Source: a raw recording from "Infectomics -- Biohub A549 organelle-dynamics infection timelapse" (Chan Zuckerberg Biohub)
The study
Live A549 human lung adenocarcinoma cells carrying fluorescent organelle reporters are imaged in 3D over time on a combined label-free and light-sheet microscope, with or without flavivirus. With this marker, the conditions are uninfected (well B1) and Zika virus at MOI 5 (well B2), six fields each.

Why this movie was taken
It is one uninfected control field (no virus or vehicle), for comparison with the Zika fields. Top panel: fluorescence, green = TOMM20 (mitochondria), magenta = mCherry viral infection sensor. From general knowledge, not the record, such sensors are anchored in the endoplasmic reticulum and move into the nucleus once viral protease cuts them. Bottom panel: label-free phase of the same field, one plane. 0.186 µm per pixel; 66 frames, 30 min apart, from 3.5 to 36 h after the other wells were infected (taking the archive's time as the first frame). Fluorescence is a projection that may not span the cells' whole depth, shown with gamma 0.7 and fixed contrast; the brightest parts can saturate. Bleaching, drift and focus are uncorrected. Fields of one well may overlap, so they are not independent replicates. The field was not chosen for what it shows and may be uneventful.

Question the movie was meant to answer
Without virus, what do the cells, their mitochondria and the sensor signal do over this period, and does any of it change?

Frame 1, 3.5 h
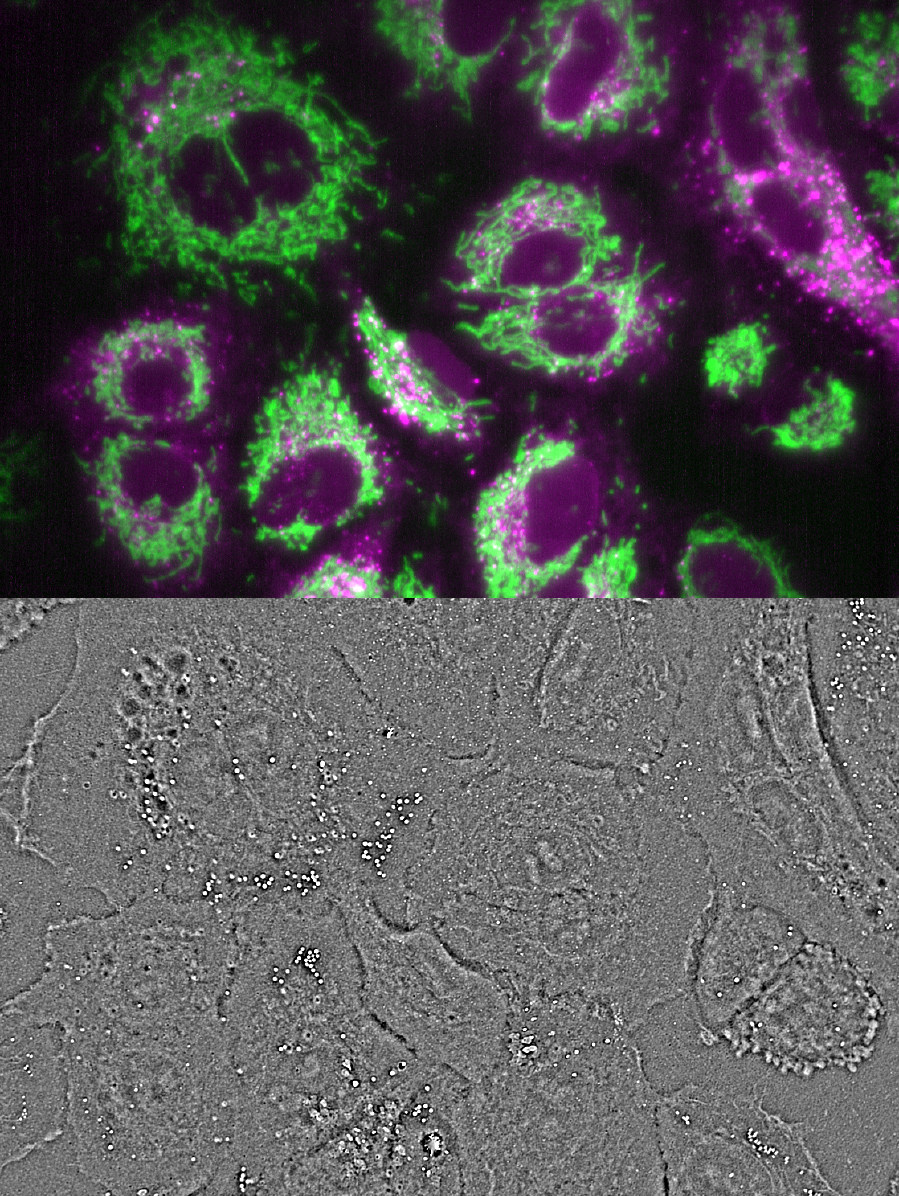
These A549 lung adenocarcinoma cells carry two reporters: TOMM20, in the mitochondrial outer membrane, and an mCherry sensor. Sensors of this type are tethered to the ER until viral protease frees them to enter the nucleus [PMC9640912]. With no virus here, the field asks how much mitochondrial shape, sensor location and cell health drift on their own through growth, division and imaging.

The cells start out attached and spread, with thin lamellae meeting their neighbours. Their mitochondria gather around the nucleus, where microtubules usually concentrate them, and range from long filaments in the touching central pair, possibly recent sisters, to denser, shorter-looking clumps in neighbouring cells.

The sensor already gives a diffuse nuclear signal in many cells, about twice the peripheral cytoplasm or more, so nuclear mCherry alone cannot mean infection. Leaky tethering or protease-independent release may explain it; mCherry has entered nuclei of uninfected HeLa cells too [PMC13399571]. It also forms perinuclear puncta, probably lysosomes, where mCherry stays fluorescent [PMC3931630]. Expression varies widely: the elongated cell or cells at the right edge, holding at least two nuclei, are bright, while the compact pair beside them shows almost none.

In phase, highly refractile granules, probably lipid droplets, cluster in several cells. The large upper-left cell holds vacuoles, and its mitochondria leave two nucleus-sized gaps, so it may be binucleate. One of the compact pair has a beaded, blebbing margin, which could mean rounding, respreading or stress.

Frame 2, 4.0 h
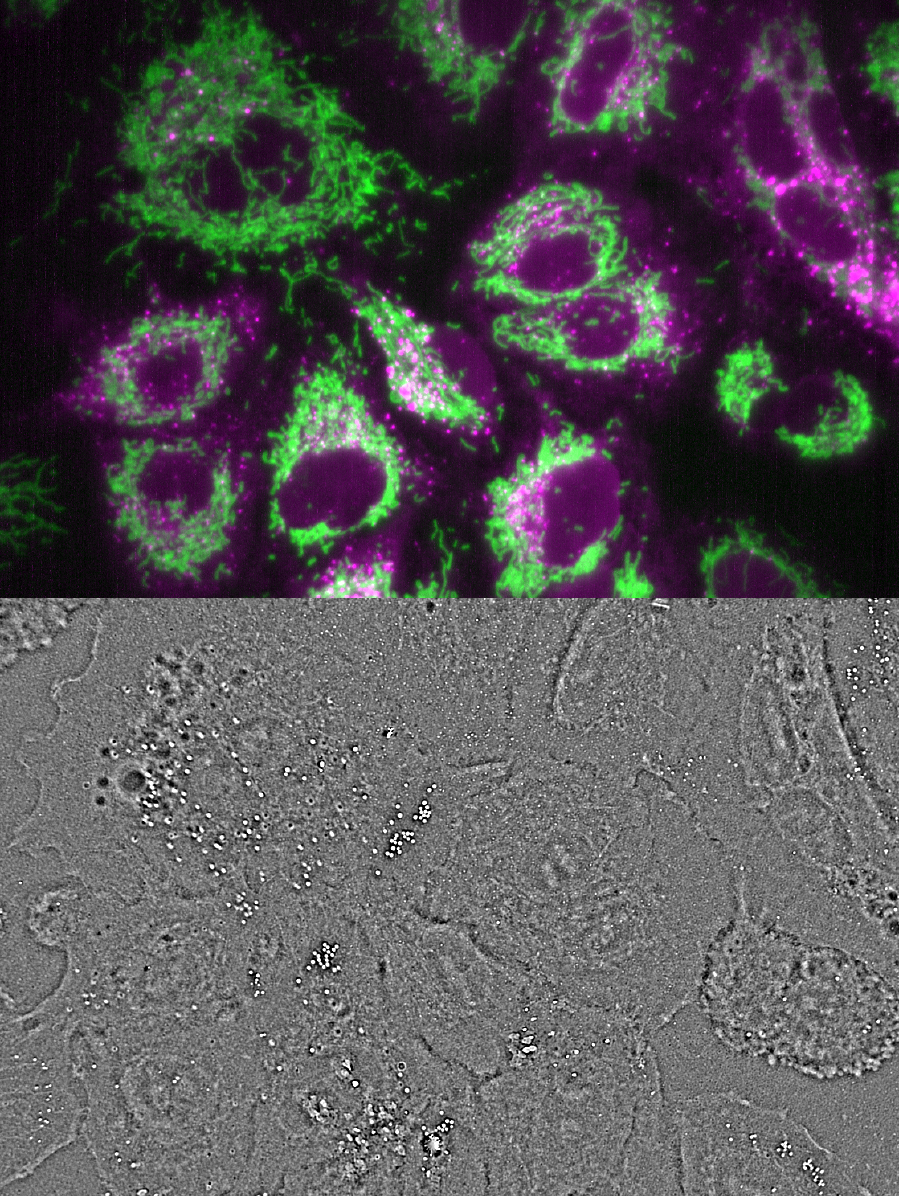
The cells mostly remodel their organelles here rather than change state. In the central pair, the straight mitochondria that jutted out beside the shared border are gone, and the network now curves closely around both nuclei. Motor transport along microtubules probably reshaped it, with fission and fusion contributing. Long filaments persist, so there is no sign of general fragmentation, although a slight focus change could alter which ones are seen.

The large vacuolated cell also reorganises: its refractile granules are spread more widely through the cytoplasm, and one vacuole is now larger than its neighbours, through swelling or fusion.

The compact pair changes most. The phase boundary between the two cells is no longer clear, and the ruffled, granular margin now surrounds both. Two mitochondrial masses remain, one a crescent around a faintly sensor-positive nucleus, so one cell has probably spread over the other; fusion is not shown.

Nuclear sensor signal is broadly unchanged, supporting a baseline present without virus.

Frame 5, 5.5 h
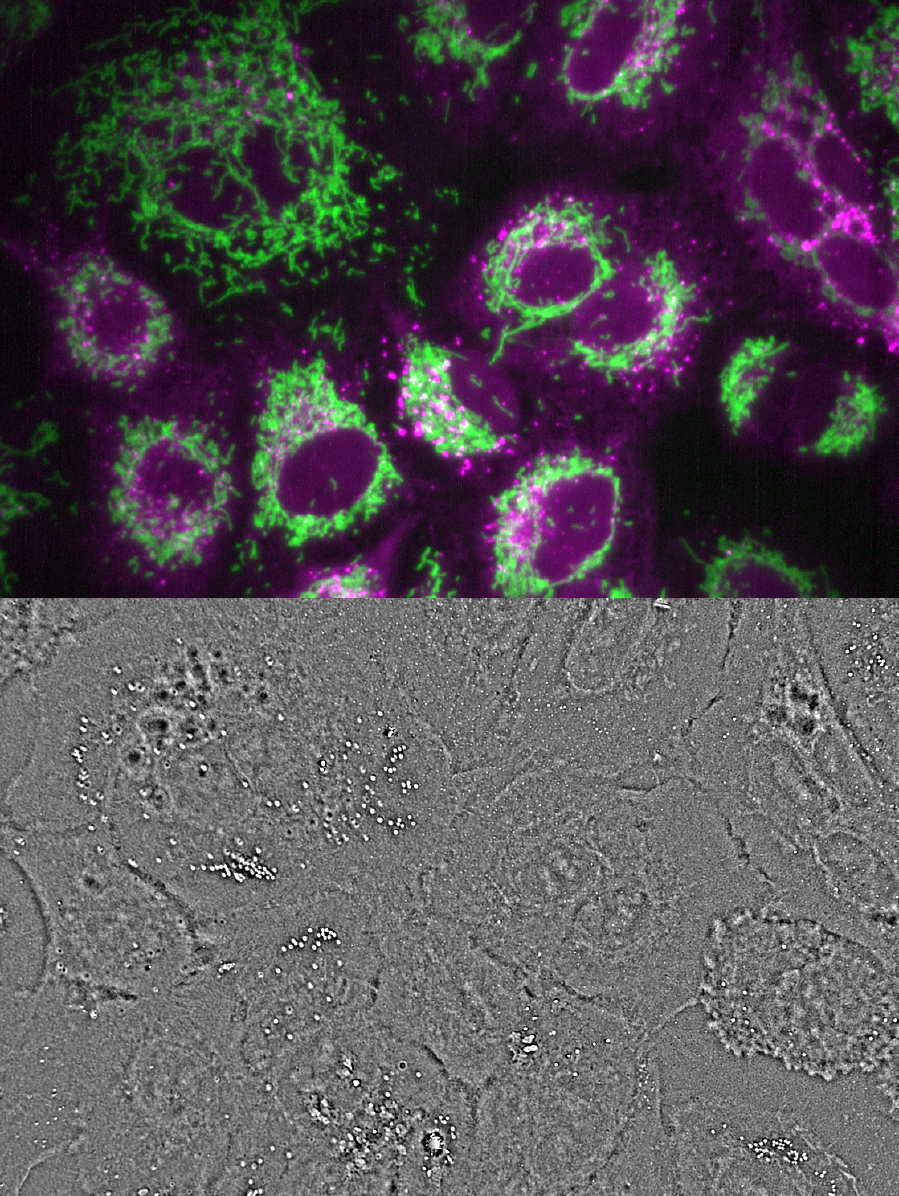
The cells keep moving and redistributing organelles, with no shared change of state. In the large vacuolated cell, the dense mitochondrial network opens into separate tubules reaching farther outward, while its refractile granules leave the vacuole region and gather near the margins. Flattening plus outward microtubule transport could explain both, though focus may affect how well the tubules separate.

The upper of the two left-hand cells migrates about 13 µm away from the centre while its neighbour stays put, so this is the cell's own movement, and its mitochondrial ring becomes rounder. The spindle-shaped central cell loses its long mitochondrial branch early, then packs its mitochondria to one side of the nucleus among larger, brighter sensor puncta. These are probably lysosomes accumulating mCherry, perhaps by ER turnover. In the central pair, the lower cell clears mitochondria from the shared border.

The compact pair shares one beaded outline, but two faint nuclei lie side by side between the two mitochondrial caps, divided by a thin line of sensor, probably ER or nuclear envelope where the cells meet. They therefore remain most likely two closely apposed cells. Nuclear sensor signal remains broadly steady.

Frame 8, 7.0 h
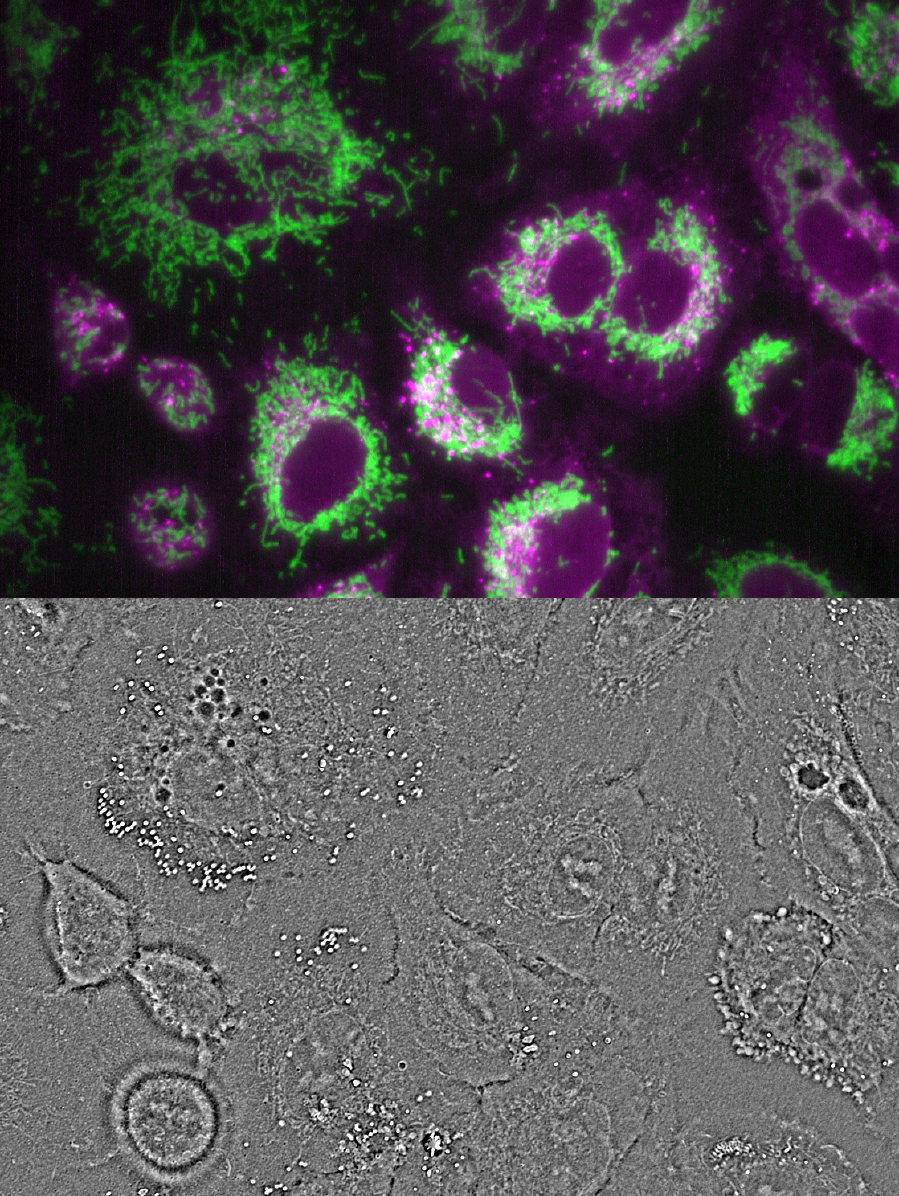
Two neighbouring cells on the left enter mitosis about half an hour apart. Both are still spread at 6.0 h. By 6.5 h the upper one has rounded into a sphere while the lower pulls in its edges. By 7.0 h the upper has split into two daughters that still touch and are already elongating, and the lower is fully round. Actomyosin tension and loosened adhesions probably drive the rounding.

In both, the perinuclear mitochondrial ring breaks up: mitochondria and sensor puncta scatter through the rounded cell, then are shared between the upper cell's daughters. The distinct nuclear sensor pool is hard to see in the rounded cells, as expected once the nuclear envelope opens. Division alone can therefore change sensor localisation without virus.

A phase boundary now also separates the compact pair's two mitochondrial caps, agreeing with the two faint nuclei. In the elongated right-hand body, the vacuoles have enlarged and exclude sensor. The other cells keep their long mitochondria and nuclear sensor signal.

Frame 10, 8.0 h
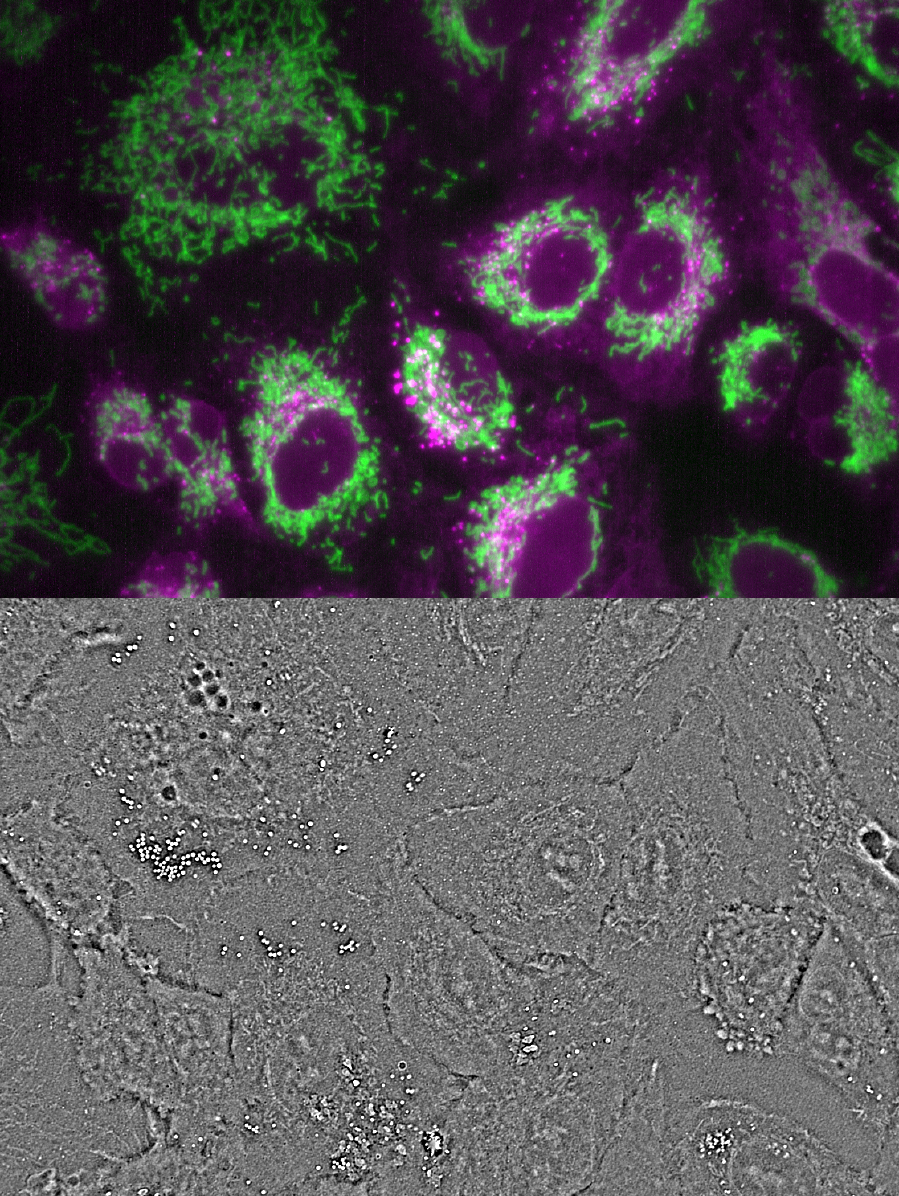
The second mitotic cell divides by 7.5 h, and daughters of both divisions leave mitosis. One of its daughters comes to rest against the nearer daughter of the upper cell, so the touching cells are probably not sisters, though 30-min sampling leaves lineage inferred. The other upper daughter migrates away, and by 8.0 h the daughters have largely flattened and rebuilt adhesions.

Nuclear sensor signal returns in the order the cells divided: the upper cell's daughter shows a distinct pool at 7.5 h, its new neighbour by 8.0 h. Nuclear envelope reassembly and renewed import or retention would explain this, with no viral cleavage needed. Their mitochondria, scattered during mitosis, gather beside the nuclei again as interphase microtubules presumably re-form.

The large vacuolated cell again shows two nuclear-like compartments at 7.5 h, strengthening the case for a binucleate or lobed nucleus, and its refractile granules cluster along one side. In the compact pair, only the cell farther from the field's edge now has a beaded margin. That cell was the flat one at 3.5 h, so beading is a passing state rather than a fixed property of one cell.

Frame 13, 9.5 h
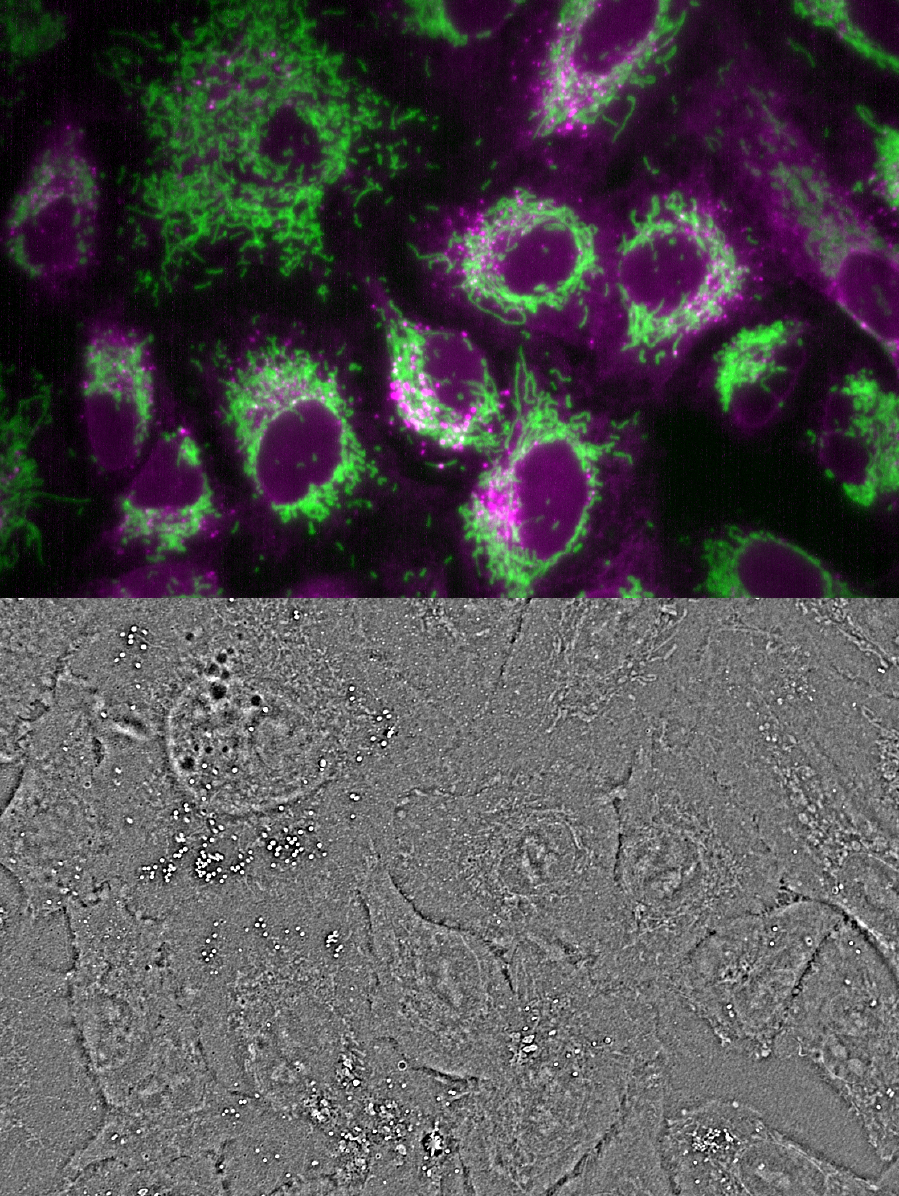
The cells settle back into spread interphase shapes, and the oddest-looking one recovers. The beaded cell of the compact pair keeps its granular margin through 8.5 h, then is mostly flat with a smoother edge by 9.0 h. That argues against it dying and favours reversible blebbing or ruffling, probably easing as the cortex reattaches to the membrane and adhesions re-form.

The touching post-mitotic daughters grow clearer, larger-looking nuclei with distinct sensor signal, and their mitochondria collect on opposite sides, facing away from their contact. Microtubule organisation has probably polarised in each.

The lower central cell moves up against the spindle-shaped cell and extends long mitochondria along that side, while its sensor puncta stay packed beside the nucleus. The central pair's nuclei separate slightly.

The large vacuolated cell develops a curved phase boundary around its centre by 9.5 h, with most refractile granules outside it, perhaps because the middle has thickened. Its mitochondria remain tubular, and nuclear sensor signal elsewhere is broadly steady.

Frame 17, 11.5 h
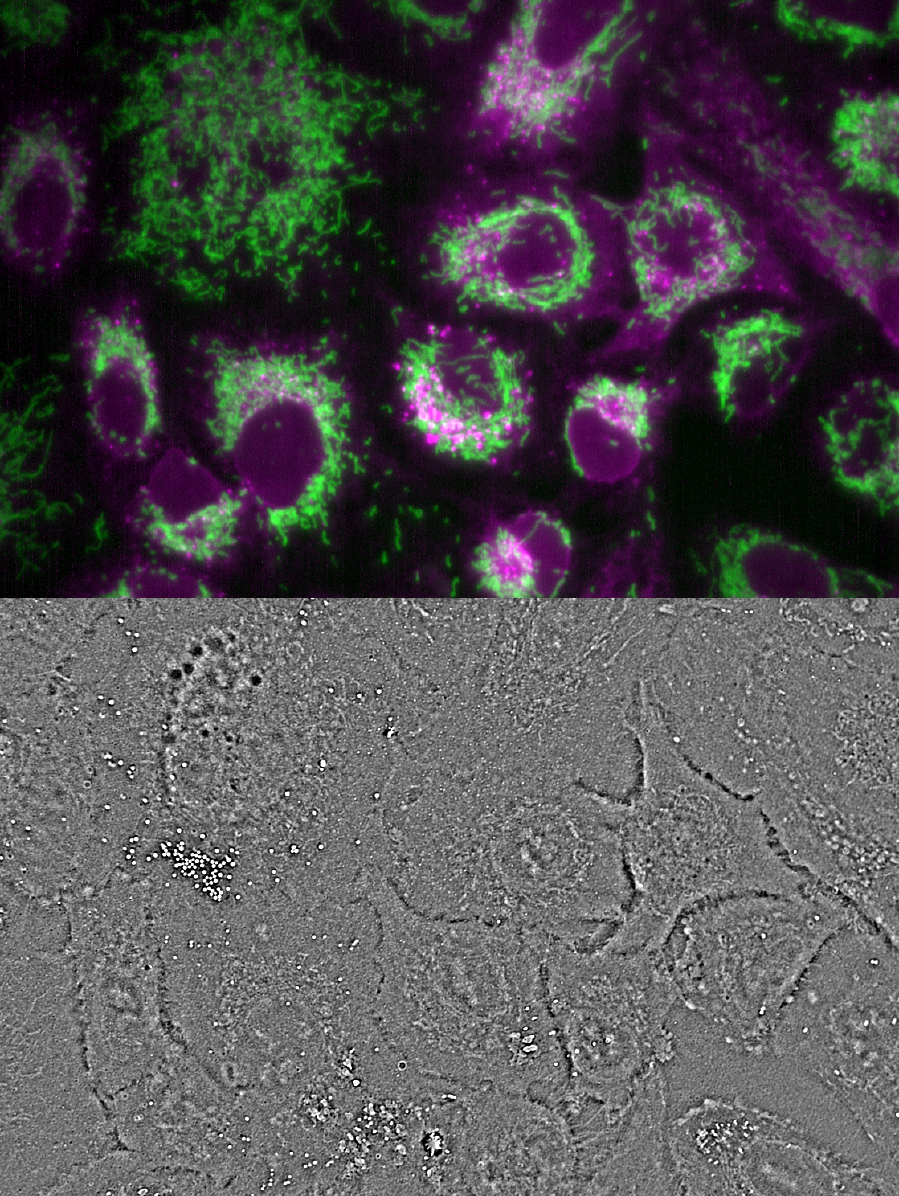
The lower central cell divides, and its daughters quickly rebuild interphase organisation. At 10.0 h it is still spread, but mitochondria and sensor puncta encroach on the nuclear area, perhaps as it enters mitosis. By 10.5 h it is rounded with no distinct nuclear sensor pool; by 11.0 h there are two separated daughters. The upper one already has nuclear sensor, and the lower shows a clearer pool by 11.5 h, again fitting envelope reassembly without virus. Both inherit puncta, clustered with mitochondria mainly on the side away from the sister, probably around centrosomes left at the former spindle poles.

The spindle-shaped cell broadens and loses its tapered end; its mitochondria spread from one side to encircle more of the nucleus, some crossing over it.

The right cell of the central pair pulls into an angular shape with thicker-looking edges, and its cytoplasmic sensor brightens against its nucleus, probably because contraction thickens the cytoplasm. The compact pair's beaded cell beads again at 10.0–10.5 h, so its smoothing at 9.0 h was temporary. In the large vacuolated cell, refractile granules pack into one cluster while the curved boundary fades, so any central thickening was temporary.

